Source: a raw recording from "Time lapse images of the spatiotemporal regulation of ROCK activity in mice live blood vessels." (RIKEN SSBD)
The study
Subcutaneous arterioles of living mice were imaged by two-photon microscopy before and after focal laser ablation. Across the collection, mice carried FRET biosensors for ROCK, ERK or PKA, or a calcium sensor in smooth muscle; some were given fasudil, hexamethonium, atropine or PBS.

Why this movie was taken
It is one control-group recording, for comparison with drug-treated mice. Single panel, one optical plane, 179 x 89 µm (0.349 µm/pixel). Grey is the sum of two near-identical emission channels, probably a widely expressed FRET biosensor (label not recorded); it shows structure, not enzyme activity. 136 frames, 1.13 s apart, 0 to 152 s. Frames 1-25 are baseline; 26-36 are black, with no images. Ablation is inferred to fall in this gap and was not imaged; imaging resumes at frame 37 (41 s). The saved target, presumably the ablation site, is 46% across and 49% down. Frames are means of 2 raw frames, smoothed, at fixed contrast, without motion or focus correction; about 27% of raw pixels are saturated. Oblique streaks in the lumen are probably moving blood cells.

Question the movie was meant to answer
Does the arteriole's structure or calibre differ after focal laser ablation from baseline, and if so where and over what time?

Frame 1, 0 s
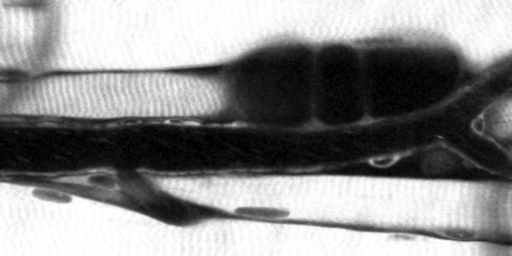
A small vessel, identified by the study as a subcutaneous arteriole, carries blood between skeletal muscle fibres, probably of the thin muscle sheet under the skin. The fibres fill with the probable biosensor and show sarcomere striations; dark ovals at their edges are probably myonuclei, which would fit a sensor largely kept out of nuclei. Three large rounded cells against the upper wall are probably adipocytes, whose lipid excludes the sensor. The lumen is dark because plasma carries no sensor.

In arterioles generally, endothelium lines the lumen and smooth muscle around it sets calibre. Calcium activates myosin light-chain kinase, while ROCK restrains myosin phosphatase and so sustains contraction (PMC12650322); endothelial signals such as nitric oxide oppose it. Focal ablation will ask whether local injury changes this balance. The saved target lies on the upper wall, beside the first adipocyte.

At baseline the arteriole is open, with a fairly even lumen about 14–16 µm wide along its straight part, a side branch leaving the lower wall and a fork farther along. Its thin wall looks continuous on both sides, without a focal constriction, and faint oblique streaks suggest flowing blood cells. Open calibre alone cannot tell us its tone or ROCK activity.

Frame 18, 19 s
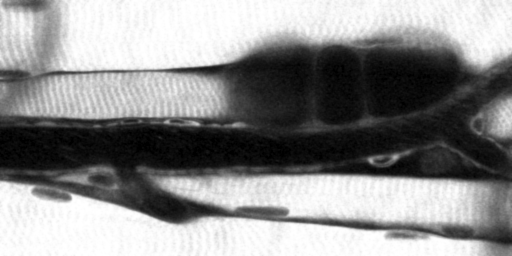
The arteriole holds a steady calibre through this stretch of baseline. Its lumen stays about 15–16 µm wide along the straight part, and the side branch and fork remain open, so smooth muscle contraction and the pressure distending the wall are probably in balance. Arterioles elsewhere can show vasomotion, often several cycles a minute. No constriction or dilation travels along this one, though 19 s could miss a slow cycle.

Faint streaks keep changing in the lumen, which fits continuing blood flow. The ring-shaped cells on the wall near the fork stay in place, with bright cytoplasm around dark, probably nuclear, centres. They may be endothelial or perivascular; shape alone cannot decide.

The first adipocyte's margin blurs and sharpens again, and myonuclei along the lower fibre come into view by 19 s. The tissue is probably moving slightly through the focal plane, perhaps with breathing, so wall changes of about 1 µm after ablation should not be read as altered tone.

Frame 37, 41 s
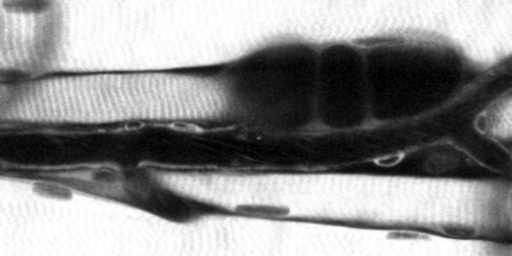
The arteriole has been injured at the target and has narrowed, both during the unimaged gap. Beside the first adipocyte, the upper wall is now broken into a ragged patch with small bright specks, probably damaged cells or debris. The adipocytes and muscle fibres keep their outlines, so the visible damage is confined to the wall.

On the straight side of the target, toward and past the side branch, the lumen has shrunk from about 14–16 to 10–11 µm. Both walls moved inward, and the ring-shaped cells became rounder as the upper wall thickened. This far exceeds the earlier drift, so smooth muscle has probably contracted. Toward the fork the arteriole is narrower too, but only by about 1 µm.

Injury could trigger calcium entry, with ROCK sustaining force, but neither was measured. The lumen remains open. Distinct oblique streaks beside the wound may be passing blood cells, and no plug or leak is evident.

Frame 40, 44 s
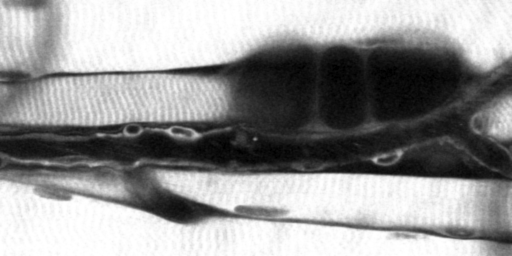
The arteriole is still narrowing, and the constriction now deepens over seconds rather than being finished when imaging resumed. On the straight side of the target, the lumen shrinks step by step from about 10–11 to 6–8 µm, tightest beyond the side branch, away from the wound. Both walls move inward together. The upper wall draws away from the muscle fibre, and the lower wall there looks layered and corrugated. In arterioles generally, contracting smooth muscle throws the inner lining into folds, so this supports active constriction. The ring-shaped cells round up further, perhaps as the wall beneath them shortens.

Focus is moving too: myonuclei in the lower fibres fade, so a little of the apparent loss of calibre, and the hazier branch mouth, may be optical. Toward the fork the vessel narrows as well, but only to about four-fifths of its baseline calibre. That difference could reflect uneven smooth muscle cover or spread of the signal, but neither is measured.

The wound remains a small hazy patch with a bright speck. The lumen stays open beside it, without a visible plug.

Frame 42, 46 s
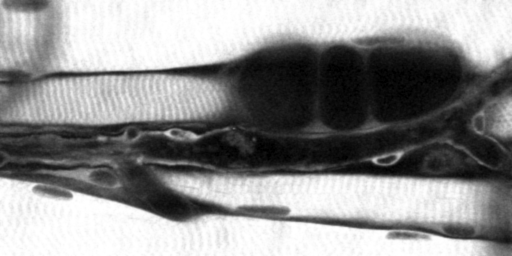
The arteriole beyond the side branch, on the straight side of the target, is constricting to near-closure. Its two bright inner linings have drawn together without a break, from about 12 µm apart at 41 s to about 8 µm now, and grey, lengthwise streaks fill the few micrometres between them. Dark gaps widen between the walls and the neighbouring fibres. Smooth muscle contraction is probably folding the lining inward. The stretch from the branch to the wound has also narrowed, to roughly 6–8 µm, but keeps a dark lumen.

Myonuclei sharpen along the lower fibres and another nucleus appears beside the branch, so the plane has shifted. It may graze the folded lining, which would explain some of the grey filling, so complete closure is not proven. The shift cannot explain the steady approach of both walls over five seconds.

At the wound, the hazy patch has grown to roughly 10 µm and bulges further into the lumen, with fine specks. It could be swollen wall cells, debris or early platelet adhesion; nothing here identifies it. It does not span the lumen. Distinct streaks near the branch at 45 s suggest that blood cells were still moving there. Toward the fork, the lumen remains open, though narrower than at baseline.

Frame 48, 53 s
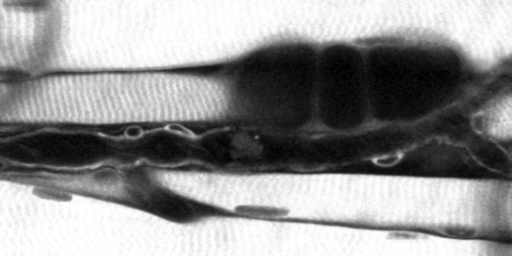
The arteriole's constriction peaks at about 46–47 s and then begins to yield. Beyond the side branch the linings are closest then; a dark lumen about 6 µm wide reappears by 48 s and widens to about 10 µm by 53 s. The nucleus beside the branch leaves focus at the same moment, so part of the grey filling was optical. Yet both walls move in and then out along a smooth course, which fits smooth muscle contracting strongly and blood pressure then distending the wall as it yields.

Relaxation is uneven. The lumen alternates between bulges and waists, and the waists facing the branch mouth and just before the wound stay only about 5–6 µm wide, which fits neighbouring smooth muscle cells shortening to different degrees. Curved streaks through the first waist suggest that blood cells still pass. The constriction also reached the fork: the vessel there narrowed by about a quarter at 47–49 s and its wall became crinkled, so contraction was not confined to the straight side.

At the wound, the patch becomes denser and more compact, about 11 µm across, and now occupies most of the lumen's visible width. Continued growth favours accumulating platelets, which would carry a widely expressed sensor, over static debris, but swollen wall cells remain possible.

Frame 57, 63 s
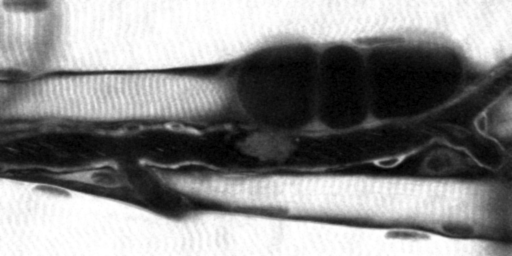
The wounded arteriole is building a growing mass inside its lumen, probably a platelet thrombus. The mass lengthens from about 12 to 20 µm, mainly between 54 and 61 s. Its edge on the straight side creeps about 3 µm toward the fork while the opposite edge advances much further, so the mass is both growing and being drawn out in that direction. In arterioles generally, platelets recruited by exposed matrix and activated neighbours accumulate, often trailing downstream, so blood probably flows toward the fork. This lobed, one-sided growth now makes simple swelling of wall cells a weaker explanation, though platelets are not labelled specifically.

Streaks on both sides of the mass and a narrow dark gap beside the lower wall suggest that flow still passes.

On the straight side, the lumen beyond the branch widens slowly, to about 10–11.5 µm, still below baseline. The waist facing the branch opens from about 5–6 to 7–8 µm, and the ring-shaped cells flatten, so smooth muscle is probably relaxing there. The branch mouth's sudden clearing between 61 and 63 s is mostly optical, because adipocyte margins and nuclei change focus together.

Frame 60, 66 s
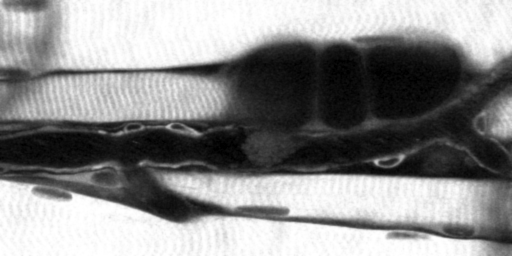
The platelet-like mass now reaches almost across the arteriole in this plane. Its lower edge comes down to the lower wall, and the narrow dark gap there at 63 s has nearly gone by 66 s, while its length stays near 20 µm and its fork-facing side tapers. Further platelet adhesion could do this, but the plane shifts at the same time, so this may be a thicker part of the same mass. One optical slice cannot show whether the lumen is blocked. Streaks beside the mass are distinct at 64 s and sparser afterwards, which could mean slower flow or simply fewer cells caught.

On the straight side, the lumen beyond the branch holds at about 10–11.5 µm with its undulating lining, so partial constriction persists without fresh contraction over these 3 s. The ring-shaped cells regain a sharp, hollow outline as focus returns, but they stay flatter than at 53 s, which supports some relaxation of the wall beneath them. The branch mouth hazes over again, supporting the focus explanation for its clearing.

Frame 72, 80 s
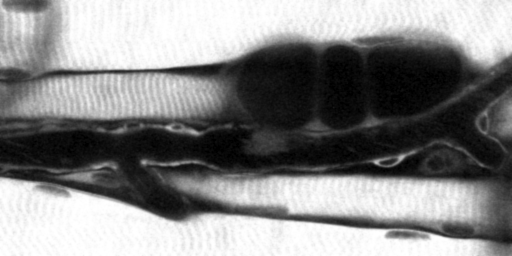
The platelet-like mass is now losing ground to the bloodstream. From about 69 s it pulls back from the lower wall, and by 80 s it is about 9–10 µm deep instead of 13, leaving an open channel beneath it roughly 4–5 µm wide. Meanwhile it keeps creeping toward the fork, and a fainter tail stretches out on that side. In laser-injured mouse arterioles, thrombi have a tightly packed core under a looser shell and are deformed and fragmented by flow (PMC10771506); drag on a loose outer layer would explain both changes, and compaction is another possibility. No detached fragment is seen leaving. Streaks beside and beyond the mass at 78 s suggest continuing flow. The near-blockage at 66 s was therefore temporary at most.

Beyond the branch the arteriole keeps slowly reopening, from about 10.5–11.5 to 11–13 µm, so smooth muscle there is probably relaxing. Between branch and wound the lumen stays about 8–10 µm wide with a waist near 7 µm, so contraction persists closest to the injury. The branch mouth's clearing at 80 s is mostly a focus shift, since myonuclei fade with it.

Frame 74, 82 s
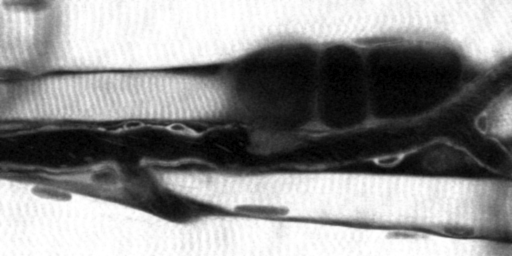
The arteriole probably holds its calibre over these 2 s, while blood keeps passing the platelet-like mass. Beyond the branch the lumen is about 11–13 µm wide; between branch and wound it is 8–10 µm, with a waist of roughly 6–7 µm, so any further narrowing is at most about 1 µm. The nucleus beside the branch and the myonuclei of the lower fibre sharpen together as the branch mouth hazes over, so a focus shift explains that small change without fresh smooth muscle contraction.

The mass now looks like a wedge, broad at the wound and tapering toward the fork. Flow could shape a thrombus this way, but this is probably another slice of the same body. The tissue resembles its focus at 66 s, when the mass nearly met the lower wall, yet a channel of about 4 µm remains beneath it. This supports a real retreat since then. Streaks beside the branch and near the wound suggest that blood cells are still moving.

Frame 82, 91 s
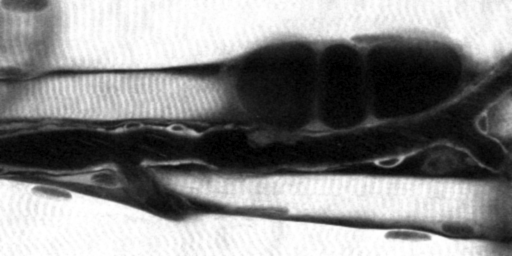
The bloodstream has probably torn away much of the platelet-like mass, leaving a smaller remnant on the wound. The mass still fills most of the lumen at 83 s. By 86 s it is ragged and drawn out toward the fork, from about 19 to 30 µm long, with wisps reaching the lower wall. By 87 s only a shallow cap remains under the upper wall, while the ring-shaped cells and lower myonuclei keep nearly the same focus, so a real loss is more likely than a focus shift.

This abrupt stretching and shedding fits weakly bound outer platelets embolizing from a firmer core, and strengthens the case for flow toward the fork. No separate fragment is seen travelling away. The remnant is about 5 µm deep, with a denser knob that stays on the wound and a fainter lobe beside it. From 88 s that lobe creeps along the wall toward the fork at about 1 µm/s, so the material left behind is still under drag.

Beyond the branch the lumen is about 11–13 µm wide, continuing its slow reopening without a jump; between branch and wound it stays 8–10 µm. Clearing the obstruction therefore brings no sudden change in tone. Fresh streaks there suggest continuing flow. The darker branch mouth at 91 s accompanies a focus change.

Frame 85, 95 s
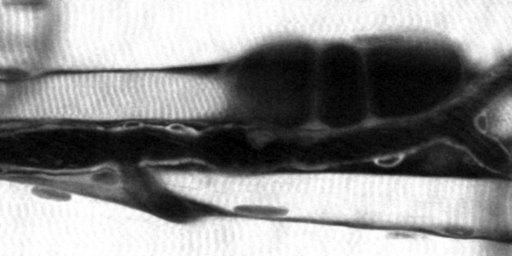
The bloodstream keeps dragging the rest of the platelet-like mass along the arteriole wall. The fork-facing lobe separates from the knob and moves a further 7 µm or so toward the fork by 95 s, at about 1–2 µm/s, while the denser knob, about 10 µm long and 5–6 µm deep, stays on the wound. The two parts therefore differ in how firmly they hold: a core attached to damaged wall and looser material sliding over it. Myonuclei and the round cell near the fork change focus from 93 s, but focus does not carry a lobe steadily in one direction. The channel beneath stays open, and faint streaks at 95 s fit continuing blood flow.

Beyond the branch the lumen is about 12–13 µm wide, still slightly below baseline, and between branch and wound it stays 8–10 µm with its waist. The ring-shaped cells hardly change. Smooth muscle shows no abrupt relaxation or fresh contraction about 8 s after the mass was largely lost, so the flow obstruction is unlikely to be what keeps the wall narrowed near the wound; sustained smooth muscle activity is more likely, though whether ROCK supports it is not measured.

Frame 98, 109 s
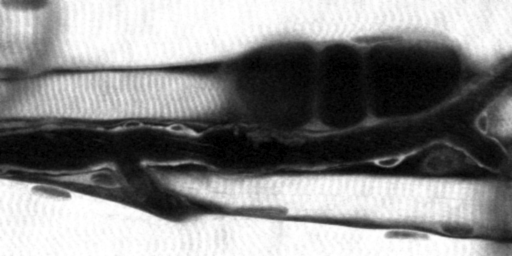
The platelet-like mass is being carried off the wound by slow sliding while fresh material collects behind it. From about 100 s the knob leaves its place and moves along the upper wall toward the fork, about 13 µm by 109 s, at roughly 1.4 µm/s. A second, fainter lump appears at the original wound position from 104 s. Together they make the lobed layer, roughly 18–20 µm long and 6–7 µm deep, at 105–107 s. The layer is therefore only partly new growth: an older aggregate is sliding downstream, and renewed platelet adhesion to the damaged wall probably supplies the part behind it. Flow toward the fork would explain the direction. Most of the lumen beneath stays open.

At 109 s the branch mouth darkens and myonuclei change focus, but the lump's steady advance over several seconds is not a focus effect. Beyond the branch the lumen is about 12–13 µm wide and nearing baseline, while between branch and wound it stays 8–10 µm with a tighter waist. Smooth muscle tone therefore lasts longest near the injury, although the maintaining pathway is unmeasured. Fresh oblique streaks at 109 s suggest that blood cells are still passing.

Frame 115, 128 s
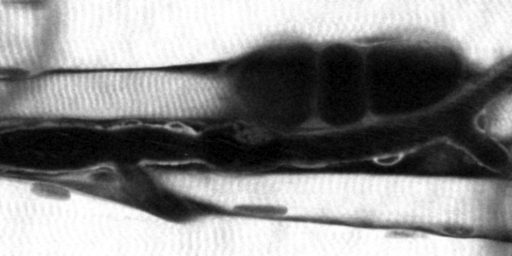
The platelet-like mass sheds an embolus that can be followed leaving. The first lump fades near the wall by about 113 s. The second, which had collected at the wound, then slides toward the fork: it moves about 8 µm between 113 and 117 s, at 1–2 µm/s, and is then swept about 14 µm in roughly 2 s. At 119 s it stands in the lumen as a clump roughly 8–10 µm across, about 25 µm from the wound, it moves a little further by 120 s, and it is gone by 122 s. Slow sliding followed by sudden acceleration fits an aggregate whose last attachments to the wall give way, and it makes flow toward the fork very likely. Myonuclei and the cell near the fork keep similar focus from 116 to 119 s.

From about 120 s a new mass gathers at the wound, on the side facing the branch. By 122–128 s it is compact and lobed, about 12 µm long and 7 µm deep. The damaged wall apparently remains adhesive, so each shed aggregate is replaced, although a focus shift at 122 s may exaggerate the regrowth.

Beyond the branch the lumen is now about 13.5–14 µm wide, close to baseline, while between branch and wound it remains about 9–10 µm. Streaks at 113 and 128 s fit continuing flow.

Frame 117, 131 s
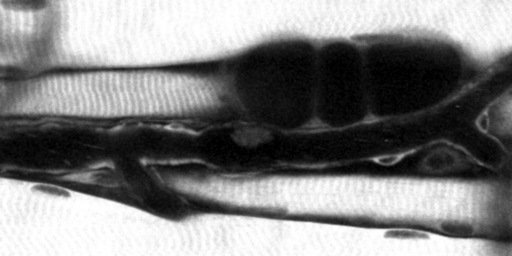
The arteriole probably keeps its constriction between branch and wound, and the platelet-like mass stays attached without visible shedding. The mass turns from ragged and mottled into a more even, dense cap, about 14 µm long and 7 µm deep. In thrombi generally, activated platelets pull on fibrin and each other, packing the core more tightly. Here, though, a slice through a denser part of the same mass is at least as likely. The branch clears, its thin wall sharpens, the nucleus beside it fades and the ring-shaped cells flatten together, so the focus has shifted.

Between branch and wound the lumen stays about 9–10 µm wide, with a waist near 7 µm just before the wound, so smooth muscle there neither relaxes nor tightens measurably. Beyond the branch it is close to baseline. Streaks beside the mass at 129 s suggest that blood cells still pass.

The round cell near the fork now shows a likely nucleus. It lies outside the vessel wall, so it is perivascular, perhaps a resident immune cell or fibroblast, and it was not newly recruited.

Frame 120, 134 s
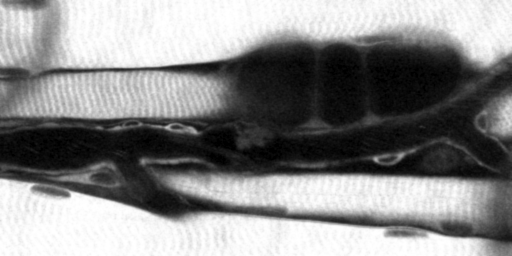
The arteriole probably keeps its constriction between branch and wound, and the platelet-like mass stays anchored without clear growth or shedding. By 133–134 s the mass is ragged and lobed again, about 15 µm long. It changes as the ring-shaped cells round up, the nucleus beside the branch sharpens and the perivascular cell near the fork loses its visible nucleus. The even cap at 131 s was therefore mostly another slice through the mass, which weakens the idea of core packing.

Between branch and wound, the lumen stays about 8–10 µm wide with its waist just before the wound. Beyond the branch it is about 13.5–14 µm, within 1 µm of baseline, and it reached this gradually through many focus changes, so smooth muscle has probably relaxed there while remaining contracted nearer the injury.

At 134 s a hazy, streaked band slants from the waist beneath the mass, leaving a dark pocket just before it. Blood cells may be streaming through the remaining channel while slower, cell-poor plasma fills the pocket; a grazed fold of the wall could look similar.

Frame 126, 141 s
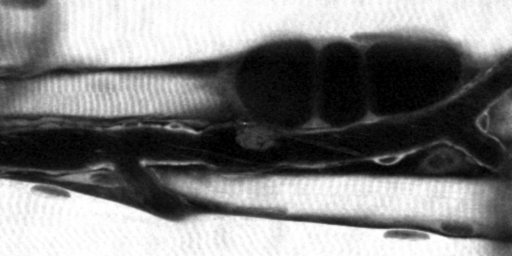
The arteriole probably keeps its constriction between branch and wound while blood streams past an anchored, restless platelet-like mass. The lumen in that stretch stays about 9–10 µm wide, so smooth muscle there shows no measurable relaxation; beyond the branch it remains near baseline.

The mass trims from about 14 to 10 µm long by 138 s, while the ring-shaped cells and the nucleus beside the branch hold their focus. It probably loses or rearranges a few loose platelets at its fork-facing edge, though no fragment is seen. By 140–141 s it looks like a dense, rounded cap 13–14 µm long, but the ring-shaped cells flatten and the perivascular cell's nucleus returns, so this is mostly another slice.

The slanted band seen at 134 s is gone by 135 s without a focus change, which favours passing blood cells over a wall fold. At 141 s, long thin streaks slip beneath the mass and beyond it toward the fork, so the channel probably still carries flow.

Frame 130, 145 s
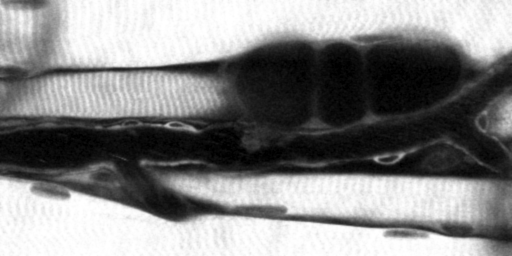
The platelet-like mass sheds loose material again, while the arteriole stays constricted between branch and wound. From 141 s a lobe splits from the mass on its fork-facing side and creeps toward the fork, about 5 µm by 145 s, at roughly 1 µm/s. It leaves a compact knob about 7–9 µm long on the wound, with only a fading haze beyond it. A myonucleus appears along the lower fibre and the perivascular cell's nucleus fades between 141 and 143 s, so some of the ragged look is another slice, but the lobe's steady advance is not. Flow is probably peeling loosely bound platelets from a firmer core, as it did earlier.

Between branch and wound, the lumen stays about 9–11 µm wide with its waist, so smooth muscle there shows little recovery about 100 s after imaging resumed. Beyond the branch the lumen is about 13–14 µm, near baseline.

A short, sharp streak at the branch mouth at 145 s probably marks a blood cell or platelet passing there, so the branch probably still receives flow.

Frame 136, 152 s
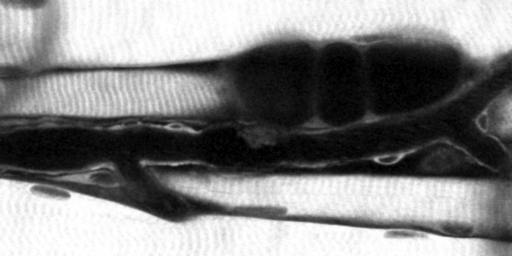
The wound is rebuilding its platelet-like mass as the recording ends. The knob of 7–9 µm at 145 s thickens and extends toward the fork, reaching about 11–12 µm by 149 s while the ring-shaped cell and lower myonucleus change little, so renewed platelet adhesion is likely. The smooth cap at 150 s is mostly a focus shift, but the lobed mass is still about 13–14 µm long at 152 s. Streaks on both sides at 150 s and an open channel beneath suggest continuing flow.

The lumen is now about 14 µm wide beyond the branch, nearly its baseline calibre, but still only 9–10 µm between branch and wound, with a waist near 8 µm. Overall, the arteriole narrowed by 41 s, came close to closing beyond the branch at 46–47 s, then reopened there over about 100 s, fast until 53 s and slowly afterwards. The side toward the fork narrowed by up to a quarter and largely recovered. Only the stretch beside the wound stayed clearly constricted. Smooth muscle contraction followed by graded relaxation is probable, but ROCK's part is untested here.

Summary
Smooth muscle sets an arteriole's calibre, and blood responds to a breach in its lining. Here, a subcutaneous arteriole between muscle fibres held a steady lumen of about 14–16 µm through baseline (0–28 s). When imaging resumed at 41 s, its upper wall was damaged at the target and its straight side had narrowed to 10–11 µm. The constriction deepened to near-closure beyond the side branch at 46–47 s, as both walls converged; only part of the grey filling there was a focus effect. The lumen then reopened, to about 10 µm by 53 s and about 14 µm by 152 s. Between branch and wound it stayed at 8–11 µm. Folded walls favour active smooth muscle contraction.

Meanwhile a mass, probably platelets, grew on the wound from 46 s, nearly spanned the lumen at 66 s and lost most of its bulk at 86–87 s. Its material crept toward the fork along the wall at about 1–2 µm/s, one aggregate after another, and broke away; fresh material kept collecting at the wound. Streaks suggest that blood kept flowing.

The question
Largely answered for this vessel. Compared with 0–19 s, frames at 41–53 s show a narrower, undulating lumen on the straight side, tightest beyond the branch at about 46–47 s. There it recovers almost fully by 152 s, fast until 53 s and then slowly. Between branch and wound it is still 9–10 µm at the end. Toward the fork it narrows by only a fifth to a quarter, with a crinkled wall at 49–53 s, and largely recovers. Structure changes at the target, where the wall is broken and carries a mass (53, 82, 131 and 152 s). The onset is hidden in the gap, and focus shifts blur changes below about 1 µm. Another control arteriole in the collection also narrowed almost to closure and then reopened, so the response is not peculiar to this vessel. Without an enzyme readout, neither can show ROCK's role.

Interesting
A conveyor of platelets: lumps slide from the wound toward the fork before letting go, and one is followed until it leaves at 119–120 s. A firm core with weakly held outer platelets would explain this. The movement is secure; the cell type is inferred. Platelet and fibrin labels, fast volume imaging and a platelet inhibitor would test it.

Recovery that depends on place: if flow runs toward the fork, as the sliding lumps indicate, the deepest constriction lies upstream and relaxes first, while the stretch nearest the wound stays tight. Lasting local signals from the wound or platelets, such as thromboxane or serotonin, could hold it; this is a guess. Calcium and ROCK imaging cell by cell, with receptor blockers, would separate these.

A wider stretch at the wound: just past the waist, beside the wound, the lumen never closes down like its neighbours and ends about 1 µm wider than at baseline. Ablated smooth muscle may be unable to contract, so pressure distends it. I am only moderately sure, because one plane could mislead. Volume imaging with smooth muscle and cell-death labels would test it.

